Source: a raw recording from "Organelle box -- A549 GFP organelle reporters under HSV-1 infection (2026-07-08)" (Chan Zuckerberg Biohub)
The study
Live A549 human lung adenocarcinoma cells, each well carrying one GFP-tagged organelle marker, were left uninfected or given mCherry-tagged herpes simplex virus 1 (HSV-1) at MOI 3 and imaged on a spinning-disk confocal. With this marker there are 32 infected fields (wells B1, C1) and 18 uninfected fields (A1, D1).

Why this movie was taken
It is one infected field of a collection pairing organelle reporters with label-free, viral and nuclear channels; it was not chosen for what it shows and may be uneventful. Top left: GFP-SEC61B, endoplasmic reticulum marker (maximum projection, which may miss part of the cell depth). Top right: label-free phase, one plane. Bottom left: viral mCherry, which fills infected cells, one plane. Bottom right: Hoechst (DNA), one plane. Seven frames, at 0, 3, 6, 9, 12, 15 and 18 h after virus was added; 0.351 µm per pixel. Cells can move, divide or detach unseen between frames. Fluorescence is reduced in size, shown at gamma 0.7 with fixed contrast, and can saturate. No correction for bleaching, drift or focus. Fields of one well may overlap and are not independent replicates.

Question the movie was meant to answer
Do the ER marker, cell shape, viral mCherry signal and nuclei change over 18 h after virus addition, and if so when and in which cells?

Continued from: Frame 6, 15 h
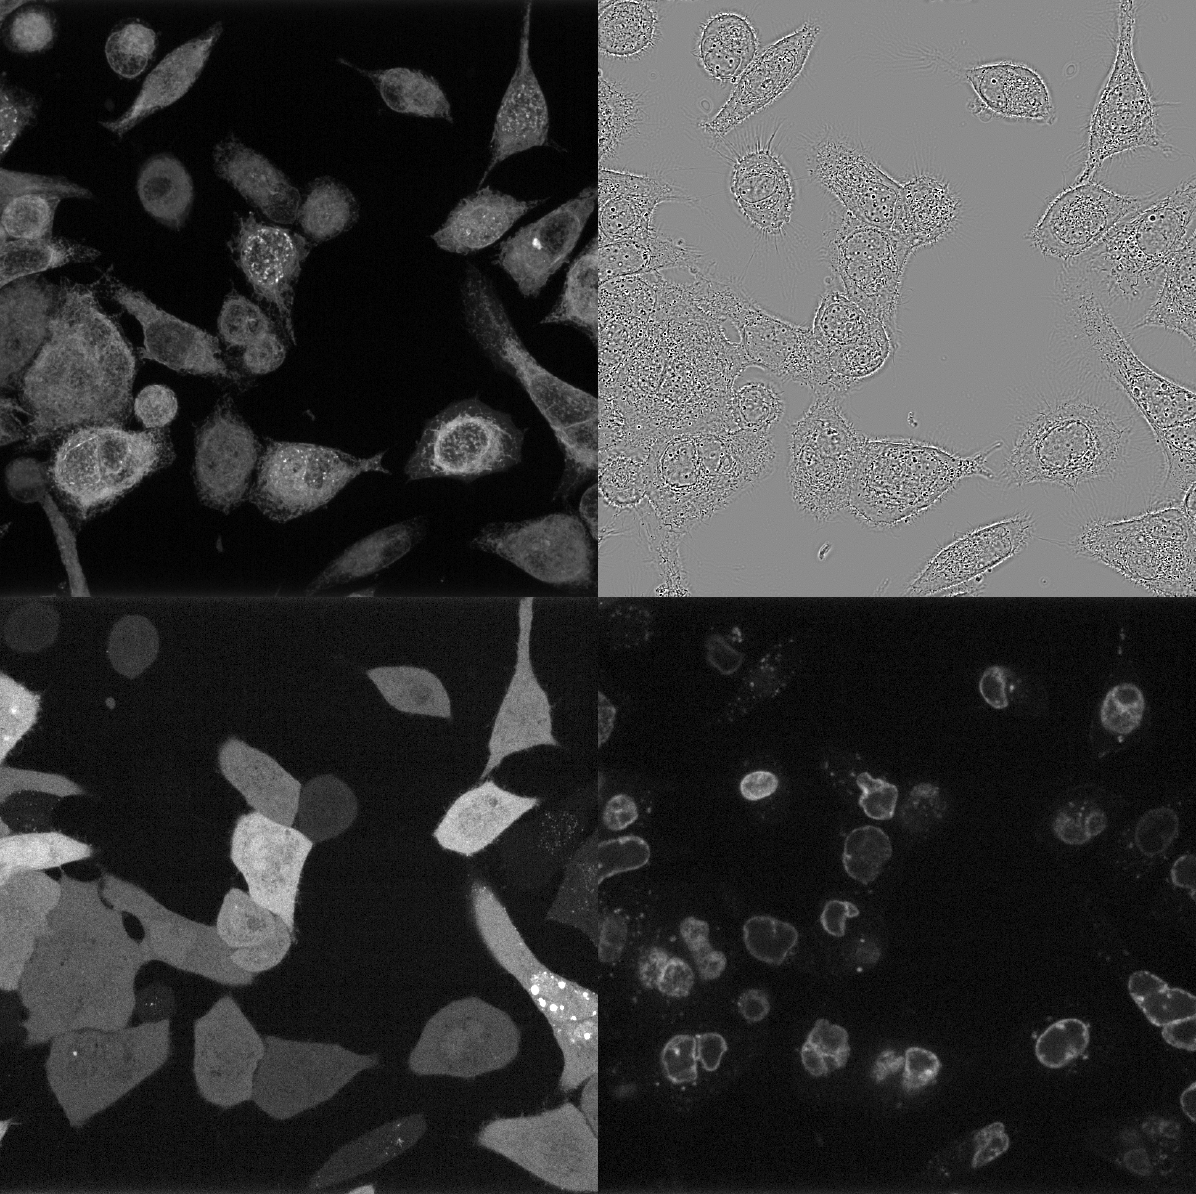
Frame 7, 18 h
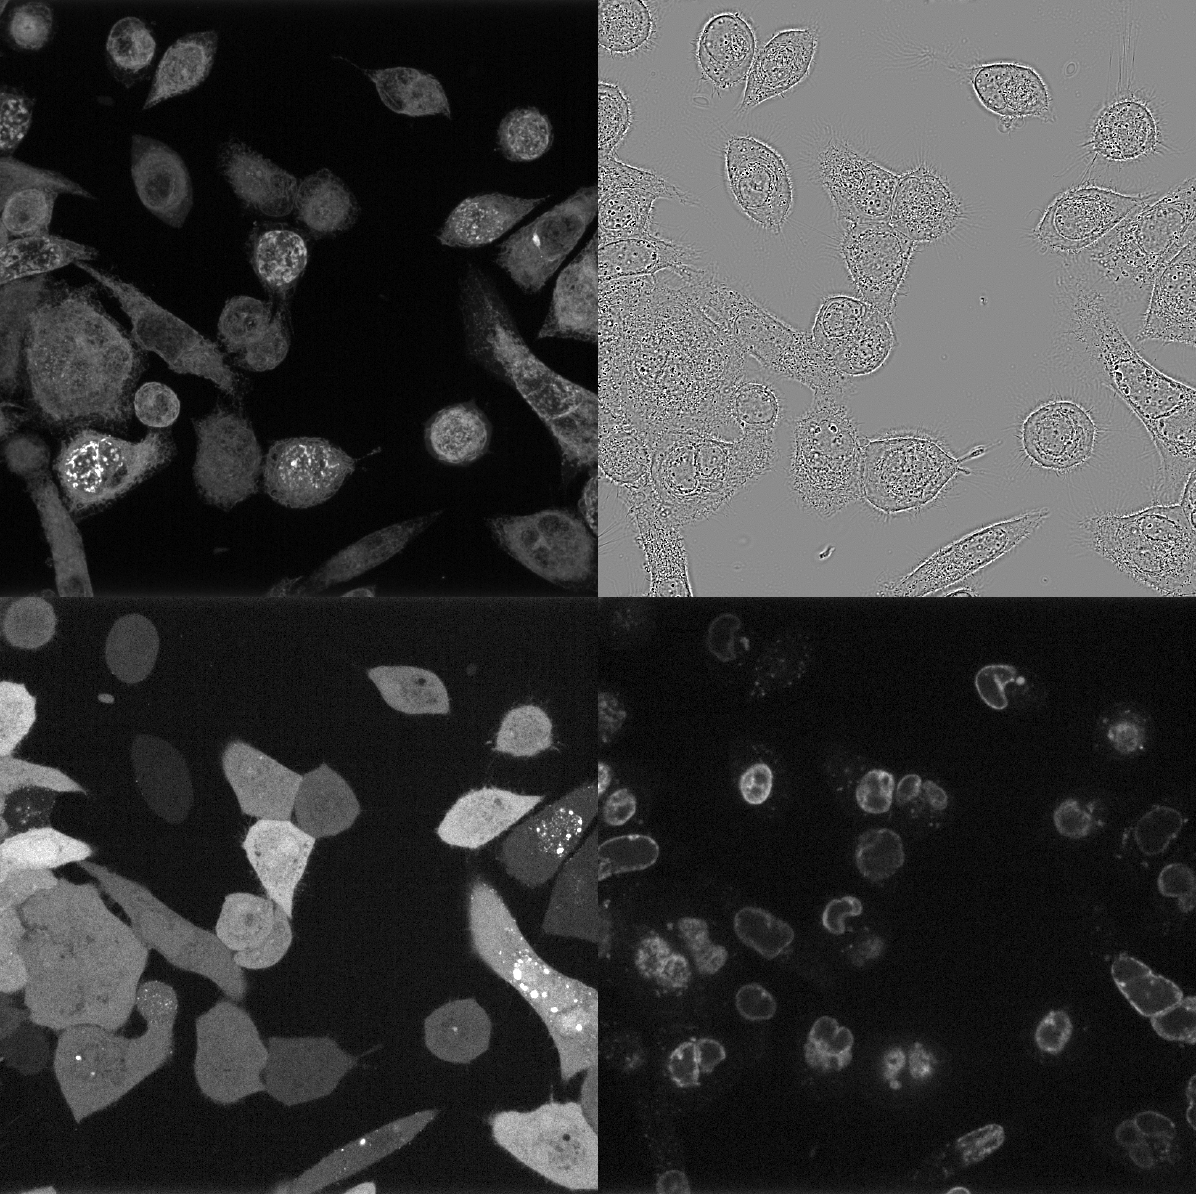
Late infection is now collapsing cell shape along with the ER. The first mCherry-positive cell and the square cell have both rounded onto retraction fibres, their SEC61B dense and granular or punctate. The square cell has halved its area and its nucleus has shrunk from about 320 to 200 µm² but keeps its rim, which argues against mitosis. Both still hold mCherry, so their plasma membranes are probably largely intact and this is rounding rather than lysis.

SEC61B has advanced furthest toward the nucleus. In the central cell its bright ball coincides with the nucleus in place and size, while the peripheral ER has faded although mCherry still fills an angular outline; this looks like accumulation at or around the nuclear envelope with loss of peripheral ER. In the lower-left cell, coarse clumps and strands now overlie the nuclei, while a lacy network survives in its side arm. The lower pair's right cell has coarser puncta and patchy chromatin but keeps its mCherry, so death is not shown; its brighter partner's ER stays smooth.

The lower-left cell's mCherry now runs into the remaining small daughter, which has risen about fivefold to the same level within 3 h. Cytoplasmic mixing by fusion explains that better than late expression alone, though overlap is possible. The former spindle-shaped negative cell has re-spread and turned faintly positive, with a more rimmed, patchy nucleus: a late onset. At least one spindle-shaped cell near the upper edge still shows no mCherry.

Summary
HSV-1 uses the nucleus to copy its DNA and the ER to make its glycoproteins, and these A549 cells changed in both. At 0-3 h they lacked viral mCherry and probably divided. Some had retracted by 3 h and many by 6 h, when one cell first clearly expressed mCherry. Reporter spread to about half the field by 9 h and to nearly all visible cells by 18 h, at very uneven levels. From 9 h, host chromatin formed rims and strands around Hoechst-poor interiors, consistent with replication compartments; by 15 h the square cell had lost most strands, as if compartments had merged. Its SEC61B-rich ER had drawn into a perinuclear ring by 9 h, as its nucleus enlarged. By 12 h two neighbouring cells on the left had probably fused. At 15 h, SEC61B in several cells gathered into puncta and strands over the nucleus, and by 18 h the central cell's SEC61B matched its nucleus while its peripheral ER faded. Rounding was often reversible, but at 18 h the first-positive and square cells rounded with dense ER while retaining mCherry, so lysis is unlikely.

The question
Largely answered. All four features change. Cell cover falls from about 52% to 28% of the field, and falls in two other infected fields, while it rises in two uninfected fields (one each from A1 and D1). Those controls show no mCherry, no Hoechst-poor rimmed nuclei and continuing mitosis, so retraction and nuclear rims go with infection. Part of the Hoechst dimming and most of the overall SEC61B dimming also occur in controls and should not be credited to virus. mCherry is absent at 0-3 h, clear in one cell at 6 h, in about half at 9 h and in nearly all at 18 h. Cells retract from 3-6 h, mostly before reporter, and some re-spread. Nuclear rims appear at 9 h, mainly in positive cells. Punctate ER over the nucleus appears at 15 h in a subset of positive cells and coarsens by 18 h; in controls bright SEC61B clumps were seen in rounded mitotic cells. Three-hour gaps limit onset times and cell identities.

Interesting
1. Nuclear change can precede clear mCherry. The central cluster's right-hand cell had a lobed, rimmed nucleus at 12 h with mCherry at background, and turned positive by 15 h; a second cell had a rim at 9 h with mCherry at the detection limit. Replication compartments may form before enough reporter matures. Moderate confidence, since focus affects both signals. Test with a fluorescent ICP8 reporter, frequent z-stacks and a viral polymerase inhibitor.

2. SEC61B gathers at the nucleus, and not in step with reporter brightness. In the lower pair, the brighter left cell kept smooth ER while its dimmer partner formed puncta. Nuclear membranes expand in HSV-1 infection, folding heavily without Us3 (PMC6584977); stage, glycoprotein load or ER stress may matter too. The mismatch is fairly certain, its cause is not. Test by correlative electron microscopy, with glycoprotein and ER-stress reporters in the same cells.

3. Infected cells probably fuse. Between 9 and 12 h a large mCherry-negative cell and a faintly positive neighbour became one body with both sets of nuclei and even mCherry; between 12 and 18 h the lower-left cell gained a nucleus as one small daughter cell vanished, then shared its mCherry level with the other. Viral surface glycoproteins can drive this (PMC8472851). Moderate confidence; overlap or late expression could mimic it. Test by mixing differently labelled cells, with gB- or gD-deficient virus as control.

